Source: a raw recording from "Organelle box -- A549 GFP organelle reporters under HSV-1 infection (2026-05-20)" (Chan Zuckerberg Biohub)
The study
Live A549 human lung adenocarcinoma cells, each well carrying one GFP-tagged organelle marker, were left uninfected or infected with mCherry-tagged herpes simplex virus 1 at MOI 3 and filmed on a spinning-disk confocal.

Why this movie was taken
It is one of 9 uninfected control fields (well A3) for the LAMP1 marker, to compare with 15 infected fields (well B3). Nobody chose it for what it shows, and it may be uneventful. Four panels show one field. Top left: GFP-LAMP1 (lysosome marker), the archive's maximum projection, which may not span the cells' whole depth. Top right: label-free phase reconstructed from brightfield, one plane. Bottom left: viral mCherry channel, one plane; no virus was added here. Bottom right: Hoechst (DNA), one plane. There are 8 frames, every 3 h from 0 to 21 h, timed from virus addition to the infected wells. Cells can move, divide or detach unseen between frames. Scale 0.349 µm per pixel. Fluorescence is reduced in size, with fixed contrast and gamma 0.7; the brightest parts can saturate. Bleaching, drift and focus are uncorrected. Fields of one well may overlap and are not independent replicates.

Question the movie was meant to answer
Without virus, do the LAMP1 signal, cell layer and nuclei change over 21 h, and how?

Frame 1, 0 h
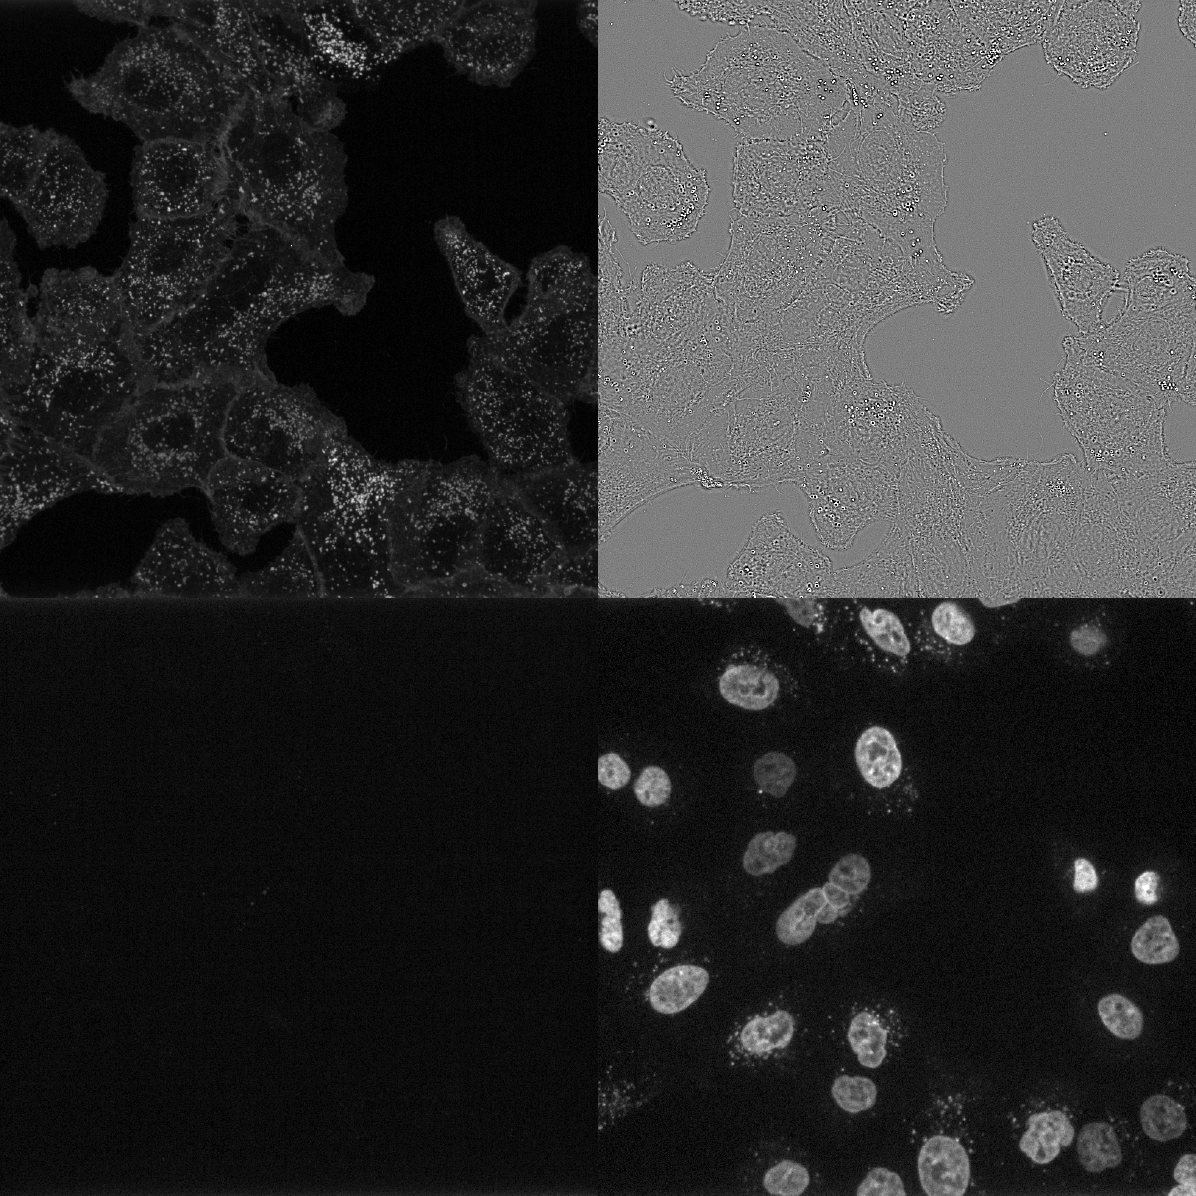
A549 cells are lung epithelial tumour cells that crawl, divide and spread into a sheet while their lysosomes digest material delivered by endocytosis and autophagy. LAMP1 is a heavily glycosylated protein of the late endosome and lysosome membrane, so GFP-LAMP1 reports where these compartments sit and how abundant they are. Motors carry them along microtubules between the nucleus and the periphery. With no virus added, this field shows what the compartment, layer and nuclei do on their own.

At 0 h the cells form a joined but incomplete sheet covering about two thirds of the field, with thin ruffled margins facing open substrate. Each holds many separate LAMP1 puncta, often gathered around the nucleus, and a few cells have much denser clusters. Faint LAMP1 along cell borders probably reflects protein passing through the plasma membrane, perhaps increased by tagged expression. The mCherry channel is essentially dark.

The nuclei look interphase, with no clear mitotic figures. One central group of abutting large and small nuclear lobes suggests a multinucleated cell, probably from an earlier faulty division. Two small (about 100 µm²), bright nuclei in neighbouring cells at the right-hand island could be recent daughters, and a similar bright pair lies at the left edge. About two thirds of the Hoechst specks around nuclei fall on LAMP1 puncta, roughly four times the chance level, so most are probably dye held in lysosomes; mitochondrial DNA could explain only a minority.

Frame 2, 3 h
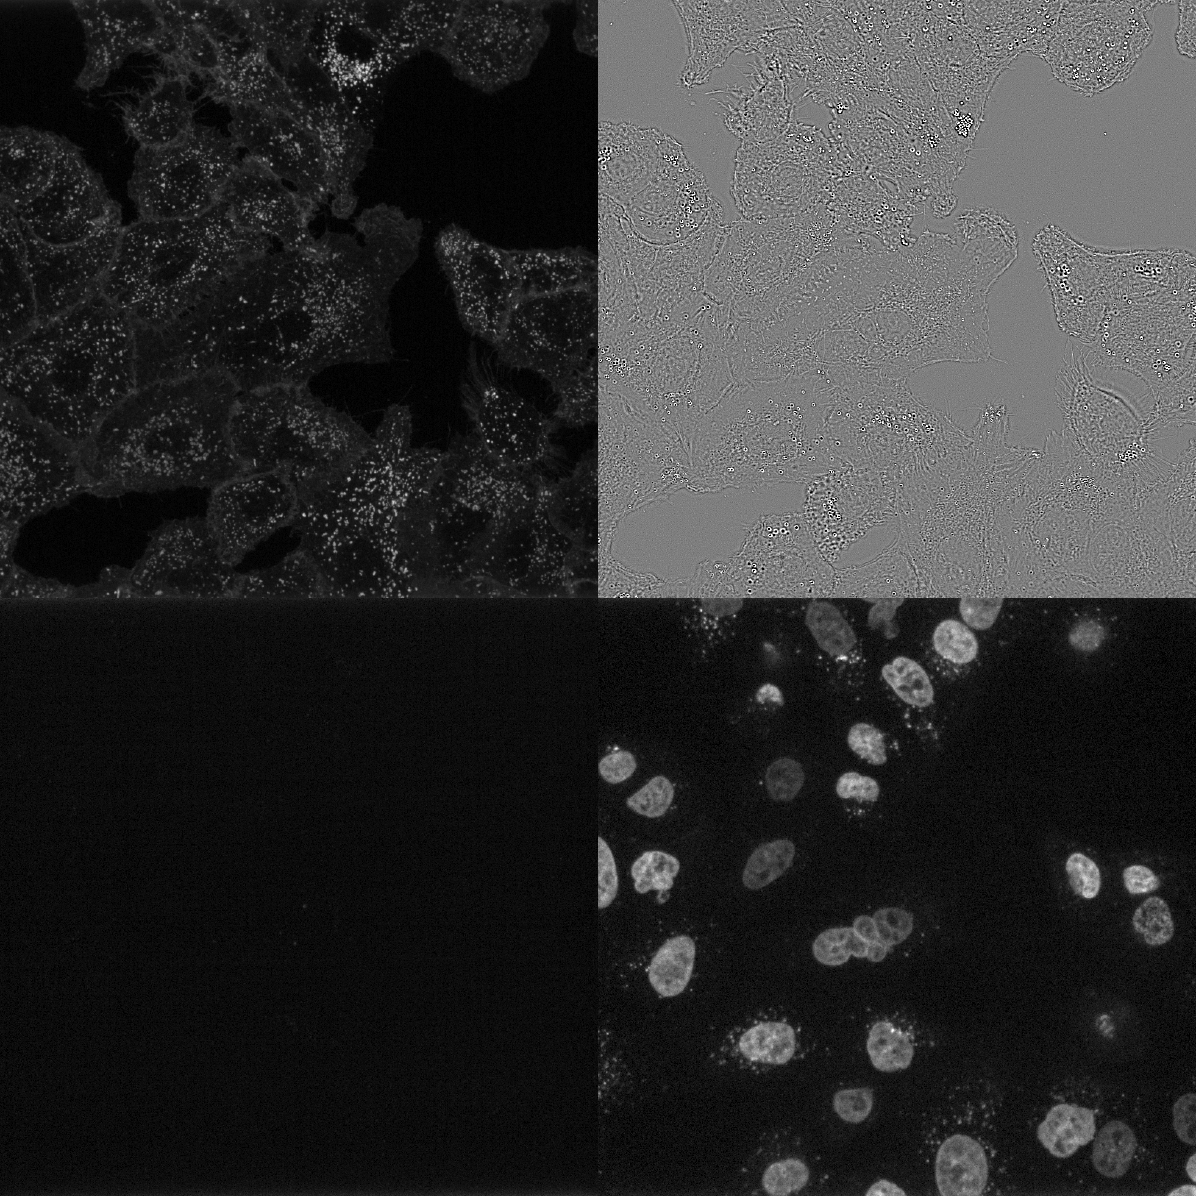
The uninfected sheet is crawling and dividing. The multinucleated cell has pushed a broad lamella into the central gap, and its chain of nuclear lobes has moved with it intact, which supports one shared cytoplasm. Where one large nucleus sat above it, two smaller ones now lie close together in adjacent cells, so that cell probably divided unseen.

At the right-hand island, a flat cell has rounded up, leaving retraction fibres anchored to the substrate. Its nucleus is now a small, blurred DNA patch, probably condensed mitotic chromosomes lifted above the Hoechst plane. The upper-left cell has also contracted onto retraction fibres around a small, bright nucleus, with a blurred DNA patch nearby, perhaps a late or recent division. The island's two small nuclei have enlarged and dimmed as their cells spread, strengthening the recent-daughters reading.

LAMP1 remains in separate puncta without a clear overall change; the densest upper cluster now sits mainly beside its nucleus. mCherry stays essentially dark.

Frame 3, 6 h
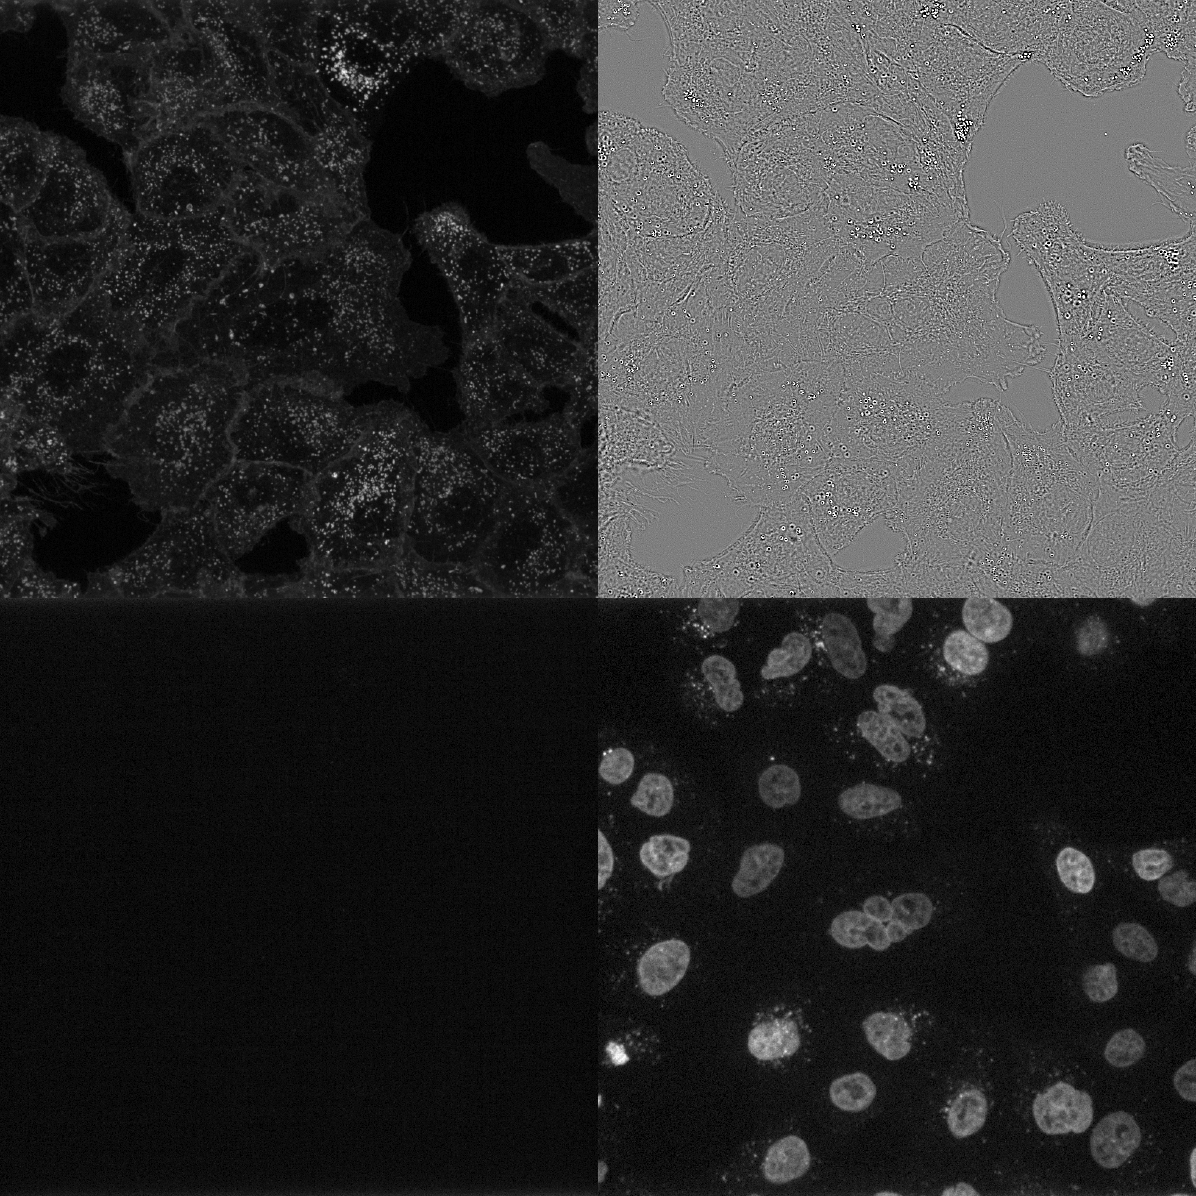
The uninfected layer is completing divisions and closing its gaps. Where the right-hand island's cell was rounded, flat cells now hold separate interphase nuclei. The island has gained about two nuclei, so that cell very probably divided; a second division or a cell moving in could explain the rest. Immigration does occur: a flat lamella that was absent at 3 h now reaches in from outside the field across the upper-right gap. The contracted upper-left cell has also given way to spread cells with two lobed nuclei, supporting a late division at 3 h. The suspected daughters above the multinucleated cell have larger, dimmer nuclei, as expected when chromatin decondenses in G1, although one now abuts an older neighbour.

At the lower-left edge, another cell has contracted onto long retraction fibres around compact, very bright DNA. It is probably entering mitosis, though death is possible. The multinucleated cell's lamella has advanced further, narrowing the central gap.

LAMP1 puncta are about a tenth dimmer than at 0 h but no finer, which bleaching, focus or a change in cell height could explain. The dense upper cluster persists and curves around its nucleus. mCherry stays dark.

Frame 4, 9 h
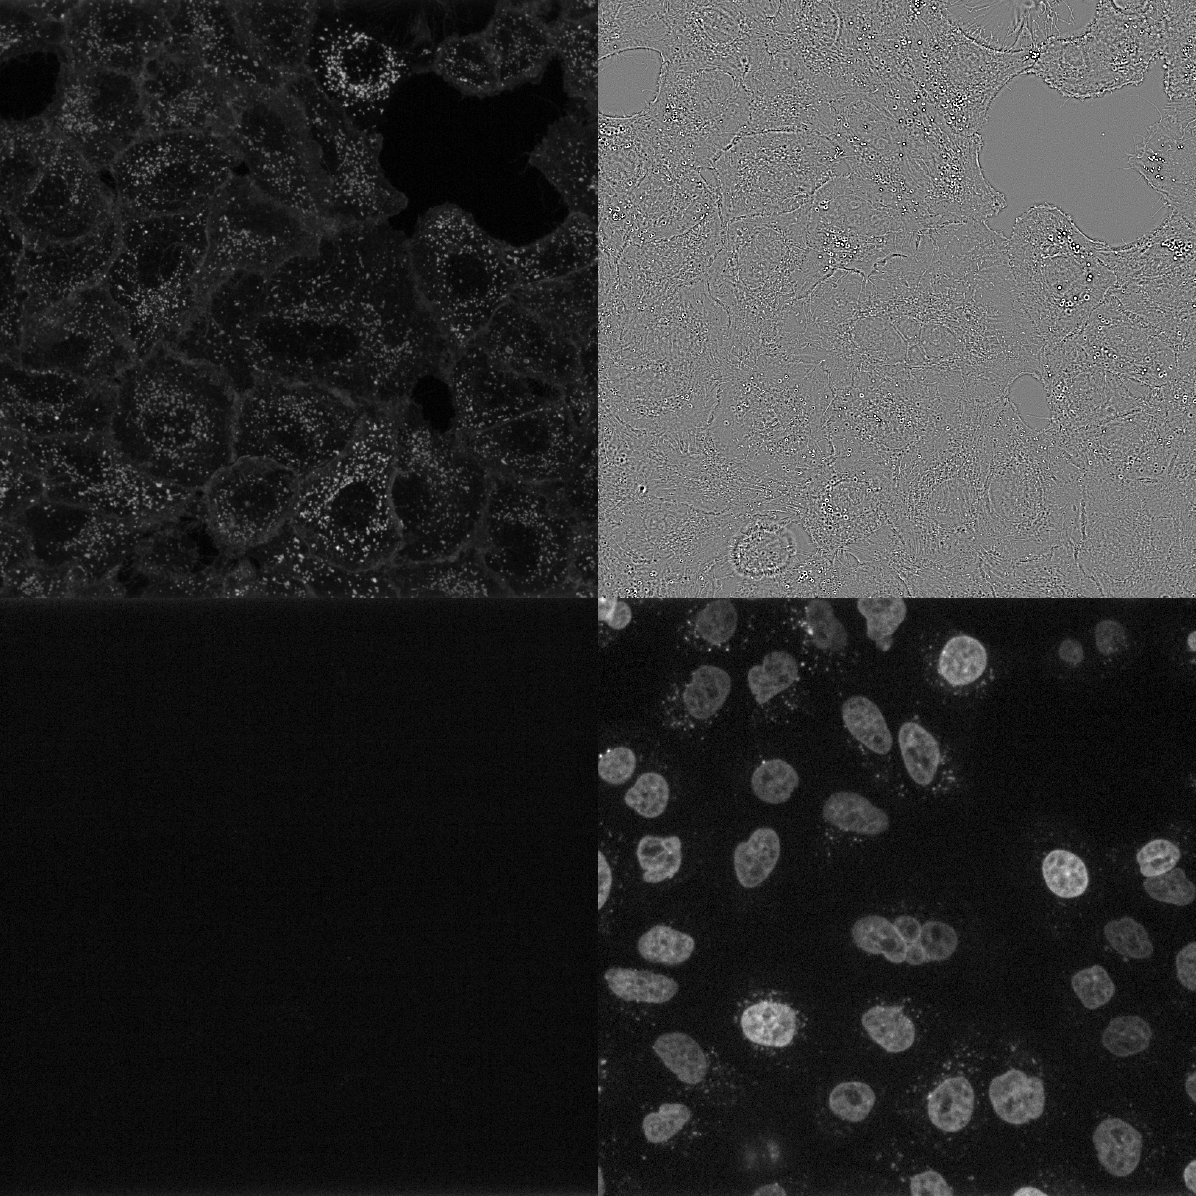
The uninfected layer keeps dividing and spreading toward confluence. The multinucleated cell's lamella has met the right-hand island, leaving only a small hole, and its nuclear chain remains intact. The former contracted cell at the lower-left edge has given way to flat cells covering most of that gap. About four interphase nuclei now occupy an area that held one large nucleus and the compact bright DNA, so death is unlikely. Mitosis fits better, with a second division or incoming cells supplying the rest.

Near the bottom, another cell has rounded up above two faint, blurred DNA patches, probably separating chromosomes in anaphase. At the top edge, a cell has retracted onto fibres and its nucleus has left view; mitotic rounding or simple migration could explain this.

Lysosomes in the densest LAMP1 cell now ring its nucleus instead of forming a crescent, consistent with microtubule-based redistribution or a shifted nucleus. Elsewhere LAMP1 remains punctate, without a clear overall change. mCherry stays dark.

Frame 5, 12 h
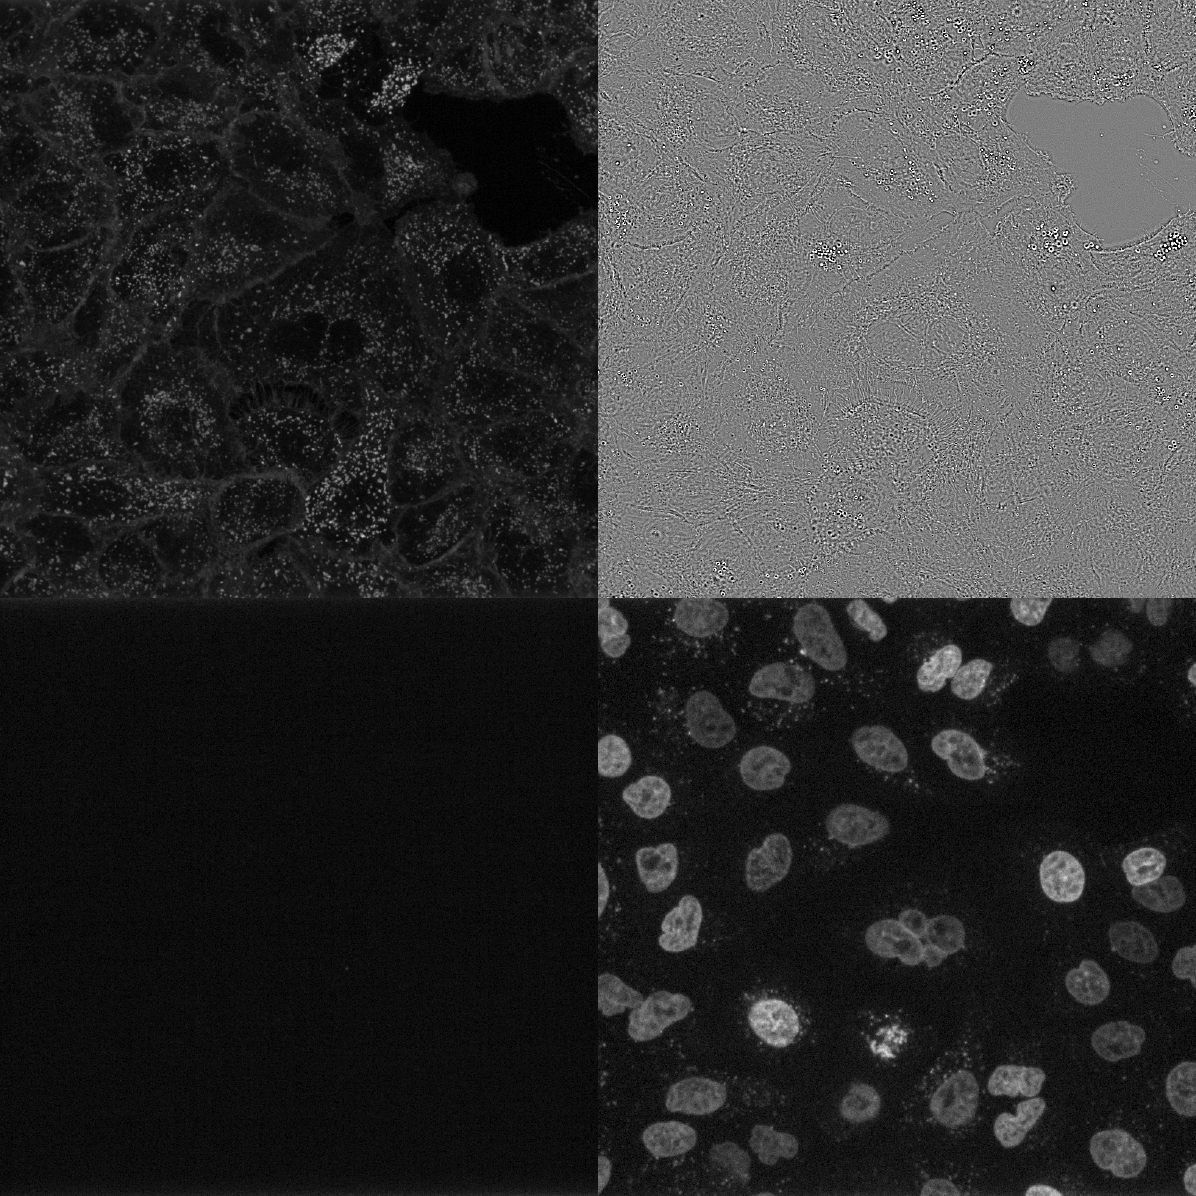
The uninfected layer is dividing and sealing its gaps, and one probable division suggests how lysosomes are inherited. The cell with the densest LAMP1, whose lysosomes ringed one large nucleus, now has two smaller, bright nuclei side by side, with a dense LAMP1 cluster on the outer side of each. Lysosomes do not re-form from scratch at division, so the parent's pool was probably split in two, perhaps around the two centrosomes. The nuclei abut and this cell's surface LAMP1 is too faint to show a border between them, so one binucleate cell is as possible as two daughters.

At the bottom, two separate nuclei have replaced the blurred DNA patches, supporting the anaphase reading. To the right, a large, indented nucleus has given way to two, probably another division. Below the multinucleated cell, a neighbour is entering mitosis: its DNA has condensed into bright clumps, and its margin has pulled back onto retraction fibres.

The upper-left gap and small central hole have closed, while the upper-right gap has narrowed to about 2,200 µm². The multinucleated cell's nuclear lobes stay together. LAMP1 remains punctate elsewhere, and mCherry stays dark.

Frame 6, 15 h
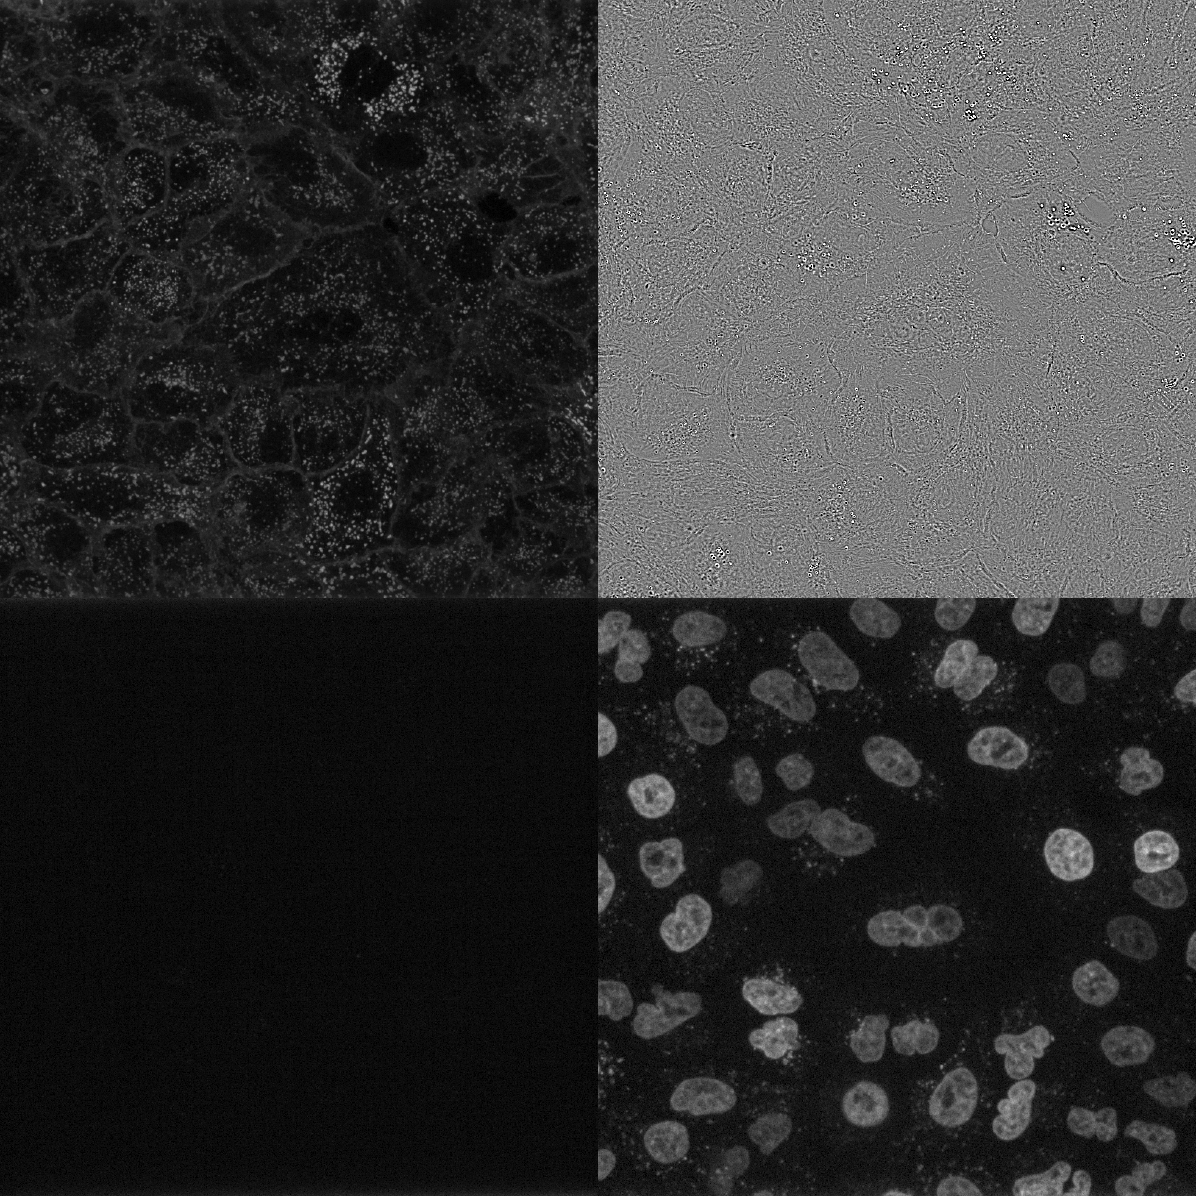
The uninfected layer has nearly reached confluence through continued division and spreading. The mitotic cell below the multinucleated cell has become two interphase nuclei separated by a LAMP1-lined border, confirming the earlier reading. The large bright nucleus to its left has also given way to a pair with a border between them, as has one nucleus in the upper left. Just below that pair, a lobed nucleus has been replaced by two in adjoining cells, one of them rounded up with its nucleus out of focus, and at the lower right a bilobed nucleus has given way to two small ones; both are probably further divisions. Several young nuclei are lobed. Lobing is common while envelopes re-form, but the pair born by 12 h at the lower right is still deeply lobed three or more hours later, so brief reassembly may not be the whole cause.

In the densest LAMP1 cell, lysosomes remain in two clusters on opposite sides, while the two nuclei between them have moved closer and now overlap, with no clear border. It may be binucleate after failed cytokinesis, although tightly apposed daughters remain possible.

The upper-right gap has shrunk from about 2,200 to 130 µm², and a lobed nucleus now lies near it, so spreading and cell entry probably both contributed. Elsewhere LAMP1 stays punctate, with puncta about a fifth dimmer than at 0 h, which focus, cell height or bleaching could explain. mCherry stays dark.

